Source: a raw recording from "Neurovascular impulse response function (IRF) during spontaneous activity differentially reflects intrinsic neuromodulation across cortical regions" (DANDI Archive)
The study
The authors image spontaneous activity across the dorsal cortex of awake, head-fixed mice and ask whether the coupling between neuronal activity and haemodynamics depends on neuromodulation. Pupil, whisking and body movement track arousal.

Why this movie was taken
It is one of many resting-state recordings, not chosen for its content; no stimulus. Female Thy1-jRGECO1a mouse, windows over both hemispheres, anterior up (picture may be rotated or mirrored). Left: population neuronal calcium (jRGECO1a). Middle: acetylcholine (GRAB-ACh). Right: total haemoglobin from reflectance (blood volume). Same field in each; single cells not resolved. Grey is each pixel's clip median, brighter is more, darker less; black to white: calcium -5.6 to +7.5% dF/F, GRAB -4.3 to +4.8% dF/F, haemoglobin -3.0 to +2.8 uM. 54 s excerpt, 0.3 s per frame; middle and right panels are sampled every 0.6 s with one frame interpolated between. Maps are smoothed, masked and corrected for haemoglobin absorption; vessel artefacts can remain, and motion and bleaching are uncorrected. No scale. Pupil (median 58%) was 62-73% from about 8 to 32 s, otherwise mostly 56-59%; whisking and movement were highest at 16-18 s.

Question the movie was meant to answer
How do calcium, acetylcholine and blood volume vary over space and time at rest, and how do they relate to one another and to arousal?

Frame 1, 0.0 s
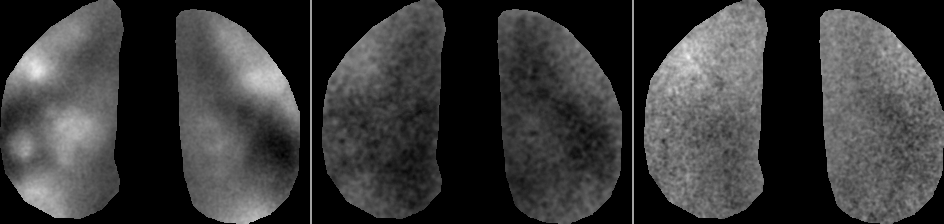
The dorsal cortex of an awake mouse is working here without a stimulus, and three linked layers of it are being read. Thy1-driven jRGECO1a reports pooled calcium in excitatory, mainly pyramidal, neurons. GRAB-ACh reports extracellular acetylcholine, which in cortex comes largely from basal forebrain axons that fire more with arousal and movement. Total haemoglobin reports blood volume, which in other work rises about a second or so after local activity as arterioles dilate, though acetylcholine and other modulators can also act on vessels. The recording asks whether that neuron-to-vessel coupling shifts with arousal.

The cortex is at a low-cholinergic moment with locally patterned activity. Neuronal calcium is high in anterolateral cortex of both hemispheres and toward the posterior margins, but low in a lateral band between them. This rough mirror symmetry fits callosal or shared subcortical drive, although one hemisphere has extra active patches in its middle and posterior cortex. Acetylcholine is about 2% below its median nearly everywhere, least so anterolaterally, consistent with a near-median pupil and little movement at this time. Blood volume is slightly below its median over posterior and medial cortex and slightly raised anterolaterally in one hemisphere, possibly following earlier activity there; a single frame cannot show the lag.

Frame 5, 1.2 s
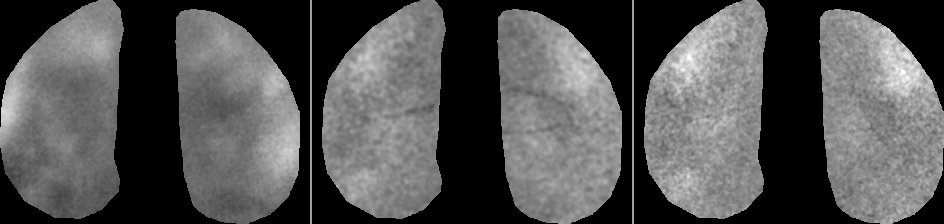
Acetylcholine is building across both hemispheres while local neuronal activity switches much faster beneath it. GRAB-ACh climbs steadily from below its median to near or above it, highest anterolaterally, so basal forebrain axons are probably releasing more transmitter, although the pupil remains near its median. The dark vessel lines now visible there show that vascular signal is not fully removed.

Neuronal calcium instead comes and goes within about 0.3 s. The lateral trough in one hemisphere became a strong burst at 0.3 s while the opposite side stayed low, deepening by 0.6 s before recovering to high at its edge. The symmetry suggested earlier therefore holds mainly anterolaterally, where both hemispheres peaked together at 0.6 s, then faded.

Blood volume is now raised in those same anterolateral regions, most newly in the second hemisphere, as calcium flattens. Delayed arteriolar dilation after repeated local activity fits, but acetylcholine rises there too, so it could contribute.

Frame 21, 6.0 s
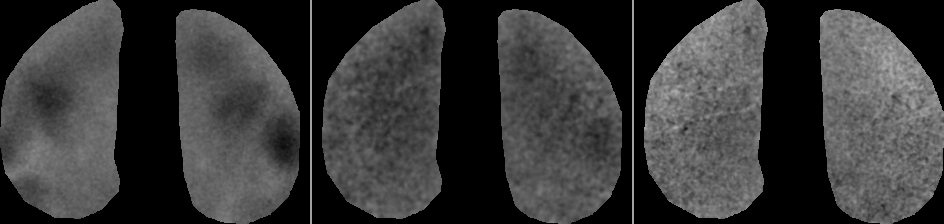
Both hemispheres fire two large lateral and anterior bursts separated by a brief collapse, and blood volume follows. Calcium rises on both sides at 1.5 s and peaks by about 1.8 s, far more strongly in the second hemisphere. At 2.4 s the anterolateral margin of both hemispheres drops deeply below median, then frontal and lateral patches fire again together at 2.7 s. A shared collapse and return within 0.3 s suggests common callosal or thalamic drive. The lateral patches, probably somatosensory, fall below median by 3.6 s, while anterolateral cortex of the second hemisphere stays active. A weaker lateral burst at 5.1 s is confined to that hemisphere, so pairing is not obligatory.

Blood volume rises laterally as the bursts end and is highest at 3.0 to 3.6 s, when lateral calcium is falling. A lag of about 1 s or slightly more fits neurovascular coupling.

Acetylcholine fell by 1.8 s, rose broadly by 3.6 s and is low again now, so the earlier "building" was a brief fluctuation, not a lasting shift. With the pupil near median, small basal forebrain fluctuations are plausible, but its swings resemble those of blood volume, so incomplete haemoglobin correction may contribute.

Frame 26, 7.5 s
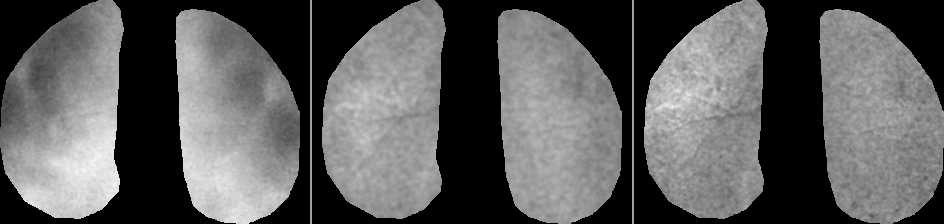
Cortical activity shifts from lateral bursts to a broad posterior and medial rise in both hemispheres, while acetylcholine recovers nearly everywhere. Calcium surges laterally on both sides at 6.3 s, but the hemispheres then part: at 6.6 s the second is suppressed laterally, about 4% below median, while the first stays active. By 6.9 s anterolateral and frontal cortex of both hemispheres is deeply suppressed together, with only mid-cortex of the second recovering. Such fast reversals probably reflect pyramidal populations alternating between synchronous firing and near-silence, under local control as well as shared callosal or thalamic drive. By 7.5 s posteromedial cortex, probably visual and retrosplenial, is high bilaterally, at about 5 to 6% above median, and anterolateral cortex is near or below median; this is new and may not last.

Blood volume rises anterolaterally by 6.6 s, more strongly and persistently in the first hemisphere than in the second, despite similar firing there, and has not risen posteriorly, as a lag would predict.

GRAB-ACh also rises in the hemisphere with the weaker blood-volume response, so haemoglobin crosstalk cannot easily explain all of it. Cholinergic release just before the pupil enlarges at about 8 s is plausible.

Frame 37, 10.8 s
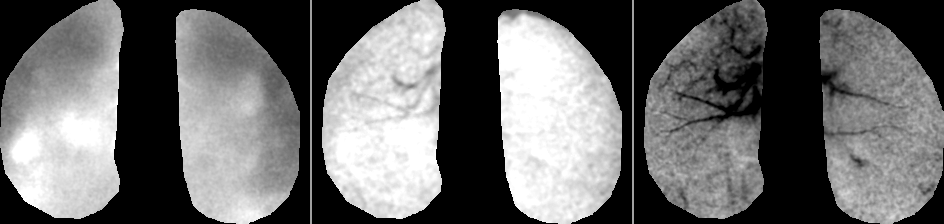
The cortex enters an aroused, moving state in which acetylcholine comes in repeated pulses and posterior cortex fires in repeated surges. GRAB-ACh jumps to about 2% above median at 7.8 s, sinks to near median at 8.4 s, climbs again by 9.0 to 9.6 s, and reaches its highest level, about 4%, everywhere at 10.8 s. With the pupil enlarged and body movement raised from about 8 s, widespread basal forebrain release is likely; in other work cholinergic axons follow both pupil size and bouts of whisker movement (PMC10238096).

Pyramidal activity sinks from 8.1 s to a modest widespread low at 9.3 s. Posteromedial cortex, probably visual and retrosplenial, then surges bilaterally at 9.6 s and again at 10.5 to 10.8 s, with two focal patches brightest in the first hemisphere. Frontal cortex stays near median, so high acetylcholine does not mean uniform excitation, but it does coincide with the posterior surges.

Blood volume rises posteromedially on both sides by 8.4 s and peaks at 9.0 s, about 1.2 to 1.5 s after the 7.5 to 7.8 s activity, bearing out the expected lag. The stronger 9.6 s burst has no comparable rise by 10.8 s. Instead, haemoglobin drops along branching medial vessels in both hemispheres, faintly from 9.6 s and sharply by 10.8 s. They converge on the midline, so they are probably draining veins, which lose haemoglobin early in locomotion in other work (PMC11931294), though brain movement could contribute.

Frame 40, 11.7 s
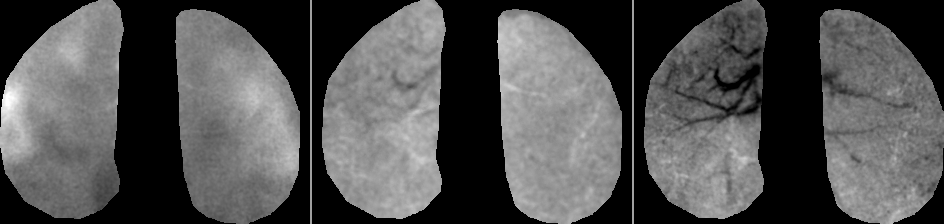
Posterior firing fades within about 0.6 s and re-forms laterally, while the acetylcholine surge subsides. The two focal patches are gone by 11.1 s, leaving posterior cortex 2 to 3% above median on both sides, and near median by 11.7 s. Lateral cortex, probably somatosensory, rises in the second hemisphere by 11.4 s and in both by 11.7 s, most strongly in the first. Callosal or shared thalamic input could pair the sides, with different local timing.

GRAB-ACh halves by 11.4 s and keeps falling, to roughly 1% above median at 11.7 s, despite the enlarged pupil. The surge was therefore a pulse of about 2 s. Acetylcholinesterase clears transmitter fast enough for this, but so fast a fall alongside calcium leaves room for a shared motion artefact.

Blood volume is modestly raised in posterior cortex of both hemispheres at 11.4 s, possibly the delayed response to the 9.6 s and 10.5 to 10.8 s surges. The medial vessel deficit persists, so a momentary jolt is unlikely; lasting displacement or a vascular change remains possible. Matching vessel lines in GRAB-ACh show residual vascular contamination.

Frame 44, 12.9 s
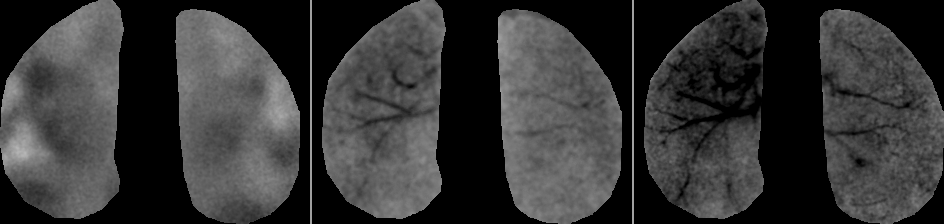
Blood volume falls across both hemispheres even as lateral cortex keeps firing, so this interval departs from the simple delayed dilation seen earlier. Haemoglobin declines steadily, by well over 1 uM, deepening along the medial vessels, spreading into their posterior branches and surrounding tissue, and more weakly reaching the second hemisphere. This progressive spread favours a vascular change over a fixed displacement. Because the deepest loss is in trunks that converge on the midline, emptying of draining veins is likely, perhaps with a pressure change from the preceding movement; an early haemoglobin drop in such veins is known at locomotion onset (PMC11931294). Arousal-linked constriction of arterioles could add the tissue component, but nothing here measures it. The 11.7 s lateral burst brings no clear local rise by 12.9 s; the wider fall may mask it.

Pyramidal activity contracts into small lateral patches, nearly lost in the second hemisphere by 12.3 s, then re-forms on both sides by 12.9 s. Adjacent troughs suggest local inhibition. Posterior cortex, probably visual, is quiet from 12.0 to 12.6 s and partly recovers.

GRAB-ACh sinks to or below median in both hemispheres despite the enlarged pupil, as body movement drops back to baseline. Dark vessel lines now stand out in it, so haemodynamic contamination may exaggerate the decline.

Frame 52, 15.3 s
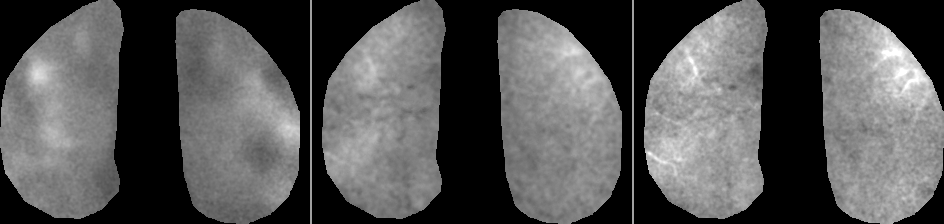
Blood volume rebounds in two stages, with a large bilateral burst in between. Tissue blood volume recovers first anterolaterally, from about 13.8 s and clearly by 14.4 s in the second hemisphere, perhaps a delayed response to the recent lateral firing, while the medial vessels stay depleted. Between 14.4 and 15.0 s these refill almost completely. Because they converge on the midline, they are probably veins draining toward the sagittal sinus, so a venous pressure change or brain displacement fits better than local arteriolar control.

Pyramidal populations fire almost symmetrically in anterolateral cortex at 14.1 to 14.4 s, just after a deep lateral trough in the second hemisphere, and are mostly quiet by 15.0 s. Thin vessels over the same regions then gain blood, about 0.6 to 0.9 s after the burst, as expected if pial arterioles dilate, although in the second hemisphere the rise had already begun with the burst.

GRAB-ACh climbs from about 2% below median at 14.4 s to its median by 15.0 s, before peak whisking. Release is plausible, but its dark vessel pattern fades together with that in haemoglobin, so crosstalk probably contributes substantially.

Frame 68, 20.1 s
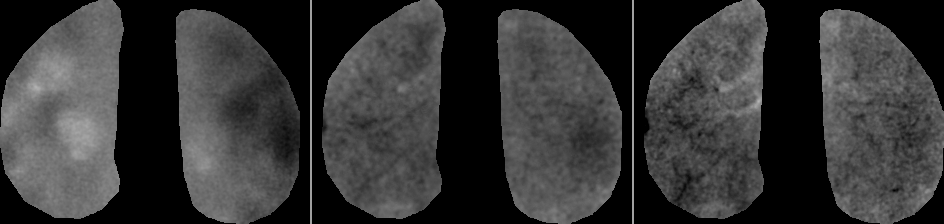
Acetylcholine surges twice as the mouse moves, while the cortex shifts its firing from front to back and then into lateral bursts. GRAB-ACh rises from 15.6 s to a broad bilateral peak at 16.8 s, near peak whisking, and peaks again at 18.0 s, so basal forebrain release is likely. Blood volume is falling at the first peak, so that one is hard to dismiss as crosstalk; the second coincides with a blood-volume surge and bright vessel lines, so it is less secure. Brain motion remains possible for both.

Pyramidal populations fall quiet anterolaterally by 16.2 s, and posterior cortex is broadly active by 16.8 s, consistent with movement-related drive. Lateral cortex then fires on both sides at 18.0 to 18.3 s, and on in the second hemisphere to 18.6 s. A shared lateral trough at 19.5 s gives way to a strong paired anterolateral burst at 19.8 s, after which the second hemisphere falls deeply silent by 20.1 s while the first keeps weak patches.

Blood volume rebounds sharply in both hemispheres by 18.0 s, most in converging medial vessels. From 18.6 to 19.8 s lateral tissue loses blood first and these vessels last, supporting venous drainage. By 20.1 s haemoglobin is low almost everywhere; the 19.8 s burst is too recent for a response, and arousal-linked constriction could contribute. GRAB-ACh falls too as movement subsides, despite the large pupil, though crosstalk may exaggerate the fall.

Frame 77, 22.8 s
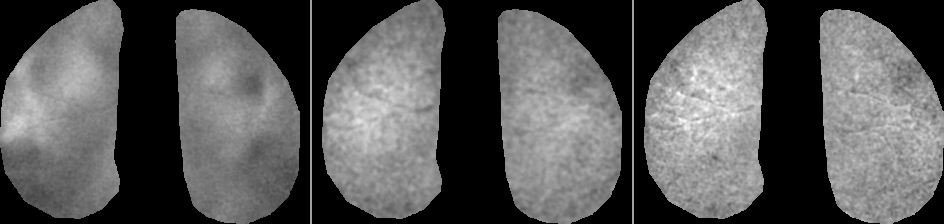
Lateral cortex rebounds from silence into strong firing, and blood volume refills across both hemispheres. In the second hemisphere the lateral trough deepens at 20.4 to 20.7 s and gives way to a large burst at 21.0 s while the first stays below median, so local pyramidal populations probably leave a down-state together. The first hemisphere's strongest lateral burst comes only at 22.2 s and outlasts the other, so commissural pairing remains loose.

Haemoglobin bottoms at 20.4 to 21.0 s, least deeply in anterolateral cortex, where the paired 19.8 s burst may have offset the loss. It then climbs nearly everywhere by 21.6 s and exceeds median by 22.2 s. At 22.8 s it is highest in the first hemisphere, although the second had the larger early burst. So uniform a climb suggests a global vascular component as well as local dilation.

GRAB-ACh plunges from 20.4 s to a trough of about 3% below median at 21.0 to 21.6 s, then exceeds its median by 22.8 s, while the pupil stays large. Body movement is back at baseline during the plunge, so a real cholinergic dip is plausible. The trough persists as blood volume begins to recover, so total haemoglobin alone cannot explain it, but its stark vessel pattern suggests oxygenation-related crosstalk or motion as well.

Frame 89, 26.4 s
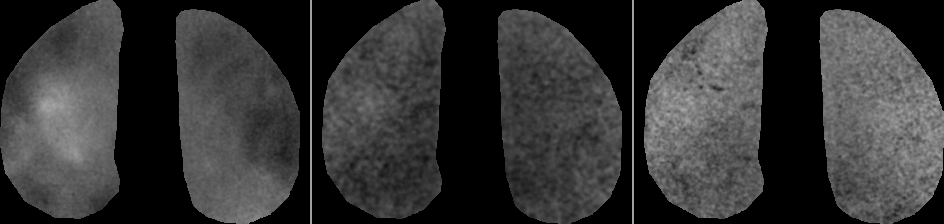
Lateral cortex keeps bursting, and blood volume peaks and drains in its wake. Haemoglobin in the first hemisphere is highest at 23.4 s, about 1.2 s after that side's 22.2 s burst, so the asymmetry fits delayed local dilation on top of any global component. By 24.6 s tissue blood volume is back near median while the converging vessels remain full, again as expected if blood leaves through veins.

Lateral pyramidal populations, probably somatosensory, fire at 24.0 to 24.6 s, most strongly in the second hemisphere, then on both sides at 25.5 to 25.8 s. The sides part by 26.4 s: the second drops into a deep lateral trough, while firing in the first shifts medially. Blood volume in the second hemisphere rises only faintly at its lateral edge by 25.8 s, weak for such activity.

GRAB-ACh is high at 23.4 s and again at 25.2 s, then plunges by about 2.5% by 26.4 s despite the large pupil. Total haemoglobin falls only about 0.6 uM in the same 0.6 s, too little to explain the whole drop. A pause in cholinergic release could contribute, but so abrupt a fall leaves motion or oxygenation crosstalk possible.

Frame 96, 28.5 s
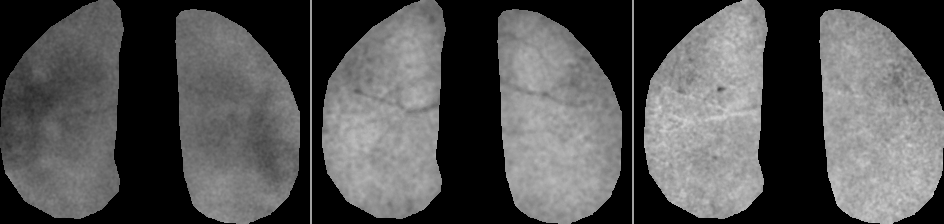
Pyramidal firing sweeps from lateral to posterior cortex, then quiets as acetylcholine and blood volume recover together. In the first hemisphere, activity steps from mid-cortex to a posterolateral patch at 26.7 s, then to the posterior margin at 27.0 s, where a small trough had just been. This could be a travelling wave or successive separate bursts. The second hemisphere's lateral trough becomes a burst by 27.0 s, alongside paired frontal patches. By 27.6 s anterolateral cortex is deeply silent on both sides while posterior cortex, probably visual, stays active. Most activity is near or below median by 28.5 s.

GRAB-ACh recovers posteriorly first by 27.6 s, then rises everywhere, so the 26.4 s plunge was transient. Blood volume is then slightly below median, so it does not easily explain that onset; release is plausible, though dark vessel lines show contamination.

Haemoglobin rises broadly from 27.9 s, roughly a second after the 27.0 s bursts. Its near-uniform spread, with vessels filling toward the midline, suggests a global component too.

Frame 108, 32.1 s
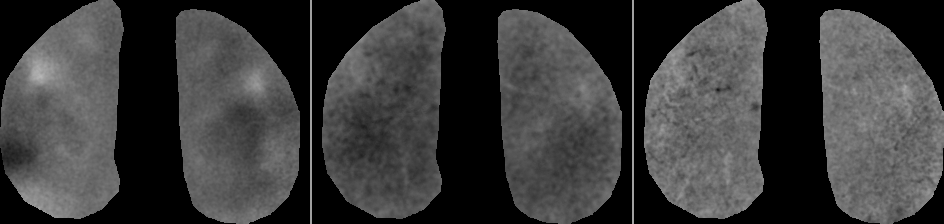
Acetylcholine drains from both hemispheres as movement and arousal wane, while anterolateral cortex keeps firing in bursts. GRAB-ACh peaks at 28.8 s, during a brief bout of body movement and whisking at 28 to 30 s, nears median by 30.6 s and is well below it by 32.1 s, lowest posterolaterally. The pupil returns toward median at about this time, so reduced basal forebrain release is likely. Total haemoglobin also falls, by nearly 2 uM between 28.8 and 30.6 s, so crosstalk may share the early part of the decline, but the further drop after 31.2 s is large for the small change in blood volume.

Pyramidal populations fire focally at 29.1 s, then broadly and bilaterally at 30.3 to 30.9 s. By 31.5 s lateral cortex is suppressed, most deeply in the second hemisphere. Paired anterolateral patches re-ignite by 32.1 s, suggesting recurrently excitable local networks with loose commissural coupling.

Blood volume peaks near 28.8 s, then falls first anterolaterally by 30.0 s, long after the 27.6 s silence there, so a local response to it is only a weak explanation. It recovers to a focal rise in the second hemisphere at 31.2 s, about 0.6 to 0.9 s after firing there, consistent with local dilation.

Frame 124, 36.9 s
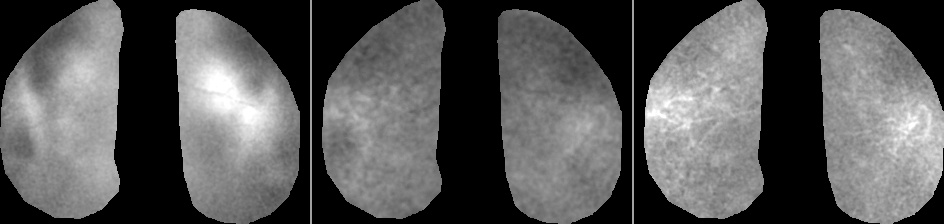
Both hemispheres fire their strongest paired burst since arousal waned, and blood volume follows locally. Anterolateral cortex first fires together at 32.4 s beside deep lateral troughs on both sides. After smaller bursts and a deep lateral trough in the second hemisphere at 34.5 to 35.1 s, pyramidal populations activate on both sides by 35.4 s, then intensely along lateral cortex, probably somatosensory, at 36.0 s. By 36.9 s the first hemisphere has partly quieted, while firing in the second has moved anteromedially, perhaps as a travelling wave or through recruitment of motor areas.

Haemoglobin rises broadly at 34.8 s and is slightly below median again at 36.0 s. It then rises laterally on both sides by 36.9 s along fine branching vessels, as expected if arterioles dilate after firing sustained for most of a second. The new anteromedial activity has no matching rise yet, consistent with a lag of about 1 s.

GRAB-ACh stays low for most of this still, near-median-pupil interval. It bottoms at 32.4 to 33.6 s with dark vessel lines, only touches median at 34.8 s together with the blood-volume rise, and falls about 2% below it again at 36.0 s. Low cholinergic tone fits this quiet period, but the swings follow haemoglobin, and the lateral rise at 36.9 s overlaps it too, so crosstalk is as plausible as local release.

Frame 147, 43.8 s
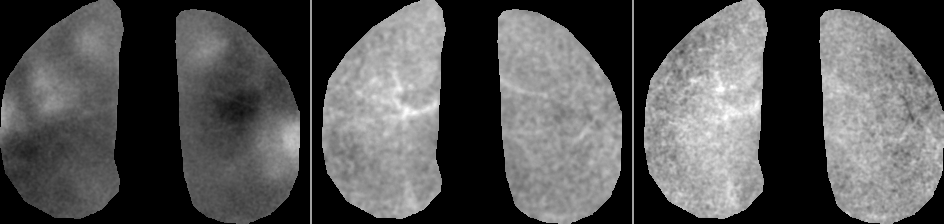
Pyramidal activity spreads from the paired lateral bursts to posteromedial cortex, and this surge recurs more weakly after a quiet interval. Posterior cortex, probably visual and retrosplenial, switches from a deep trough at 37.8 s to the strongest widespread firing of the clip so far at 38.1 s, surges again at 38.7 to 39.0 s, and is near median by 39.6 s. Most cortex is below median at 40.8 s. Paired frontal patches and a far-lateral patch, strongest in the second hemisphere, fire at 41.4 s beside deep troughs. Posteromedial cortex then fires on both sides at 42.0 s and mid-cortex at 42.9 s, before weak focal firing returns by 43.8 s.

Blood volume first follows locally: vessels fill near the second hemisphere's anteromedial burst by 38.1 s, confirming the expected lag, and posteromedially in the first by 39.0 to 39.6 s. Haemoglobin falls broadly by 41.4 s, then rises above median everywhere by 42.6 to 43.2 s, mainly in the first hemisphere. The 42.0 s surge could contribute, but the breadth and the bout of body movement at 42 to 44 s suggest a systemic or venous component.

GRAB-ACh stays 1 to 2% above median from 37.8 to 40.2 s, as whisking rises, dips at 41.4 s and peaks again at 43.2 s with the movement bout. The pupil is only near median, so movement marks these pulses better. Vessel lines that switch from dark to bright show that crosstalk contributes as well.

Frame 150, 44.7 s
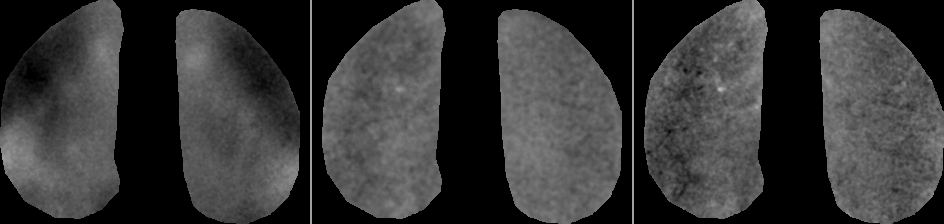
Lateral cortex fires a brief burst, mainly in the second hemisphere, and then falls silent on both sides, while blood volume drains before any response to that burst would be due. Pyramidal activity at the far-lateral edges peaks at 44.1 s, only weakly in the first hemisphere, and is gone by 44.4 s, leaving a posterolateral trough in the second. By 44.7 s both hemispheres carry near-mirror anterolateral troughs beside renewed posterolateral and weak frontal activity. Shared callosal or thalamic input could synchronise these silences, with neighbouring networks released at different times.

Haemoglobin falls broadly by 44.4 s, deepest laterally, while medial vessels keep more blood. This fits the end of the 43.2 s peak, with tissue emptying before veins; a dilation following the 44.1 s burst would be expected only from about 45 s.

GRAB-ACh remains slightly above median at 44.4 s, then falls below it by 44.7 s while haemoglobin barely changes. Total haemoglobin alone therefore explains this decline poorly. The bout of body movement has just ended, so reduced acetylcholine release is plausible, though oxygenation crosstalk or motion remains possible.

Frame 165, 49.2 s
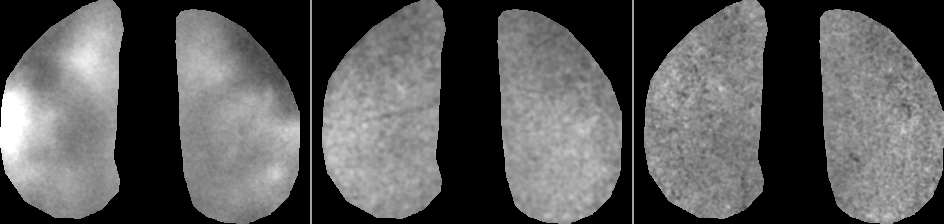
Pyramidal activity cycles between posterior and lateral cortex around a deep cortex-wide lull, and blood volume again follows with a delay. The first hemisphere fires far-laterally at 45.0 s while the second is suppressed, and posterior cortex, probably visual, fires bilaterally by 45.6 s. By 46.2 s activity is left in mid-lateral cortex of the second hemisphere and a small patch beside a deep trough in the first. From 46.5 to 47.1 s nearly all cortex sinks below median, about 3% on average, as if a shared down-state spread over both hemispheres. Paired anterolateral bursts at 48.0 and 48.9 s alternate with posterolateral firing on both sides at 48.6 s, and by 49.2 s the strongest burst is far-lateral in the first hemisphere, with frontal patches.

A branching vessel in the second hemisphere's anterolateral cortex begins to fill at 45.0 to 45.6 s while surrounding tissue is still depleted, about 0.9 to 1.5 s after firing there at 44.1 s, as expected of a dilating arteriole. Haemoglobin then recovers to about median by 46.8 s, and above it posteriorly, about 1.2 s after firing there; its breadth suggests a systemic component too. The newest burst is too recent for its full response.

GRAB-ACh stays low through the lull, then rises broadly by 49.2 s with haemoglobin near median and body movement increasing again. Release is plausible, but the earlier dark vessels indicate oxygenation crosstalk or motion.

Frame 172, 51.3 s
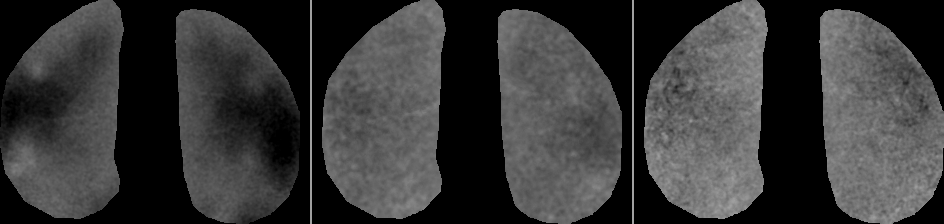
Paired anterolateral networks escape a deep frontal silence, fire together and collapse within about a second. In the first hemisphere, the far-lateral burst fades by 49.5 s, leaving modest posterolateral activity. Frontal cortex is strongly suppressed on both sides by 50.4 s. Pyramidal populations then build near-mirror anterolateral bursts that peak at 51.0 s beside lateral troughs, and by 51.3 s those troughs have deepened and spread. Callosal or shared thalamic drive could align this firing, with local inhibition or a down-state ending it.

Blood volume rises in both hemispheres by 49.8 s, most at the lateral edge of the first, where it remains raised at 50.4 s, about 0.6 to 1.2 s after the burst there. Haemoglobin then falls anterolaterally on both sides and is low even as those regions fire at 51.0 s. This probably reflects the earlier silence; the new burst's dilation is not yet due.

GRAB-ACh peaks near 49.8 s, about 2% above median, during raised body movement at 48 to 50 s, then falls to about median by 51.0 s. Vessel lines are faint in it at this peak, so brief release is more credible than in swings with stark vessels, although blood volume rises at the same time.

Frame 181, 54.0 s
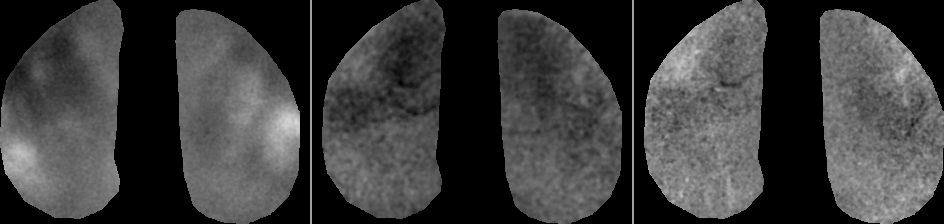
Anterolateral cortex now receives the blood-volume response still pending in the last note, while neighbouring lateral networks keep alternating between silence and firing. Haemoglobin rises focally over the second hemisphere's anterolateral patch by 52.2 to 52.8 s and more broadly in the first by 53.4 to 54.0 s. The former follows the 51.0 s burst by about 1.2 to 1.8 s, as local dilation predicts; the latter could also reflect renewed firing at 52.2 to 52.5 s.

In the second hemisphere, lateral pyramidal populations leave a deep trough at 51.6 s for a strong burst at 52.2 s, then fall silent again by 52.5 s, while lateral cortex of the first stays suppressed. This burst lasts about 0.3 s between deep silences and brings no clear local haemoglobin rise by 54.0 s, so vessels probably follow activity summed over about a second, in which the silence cancels the burst. Paired anterolateral bursts at 53.4 s give way to asymmetric lateral and posterolateral firing.

GRAB-ACh falls, mainly anteriorly, and is lowest near 52.8 s, then recovers posteriorly, with movement back at baseline. Its dark vessel lines outlast those in haemoglobin, suggesting oxygenation crosstalk or motion alongside any reduced release.

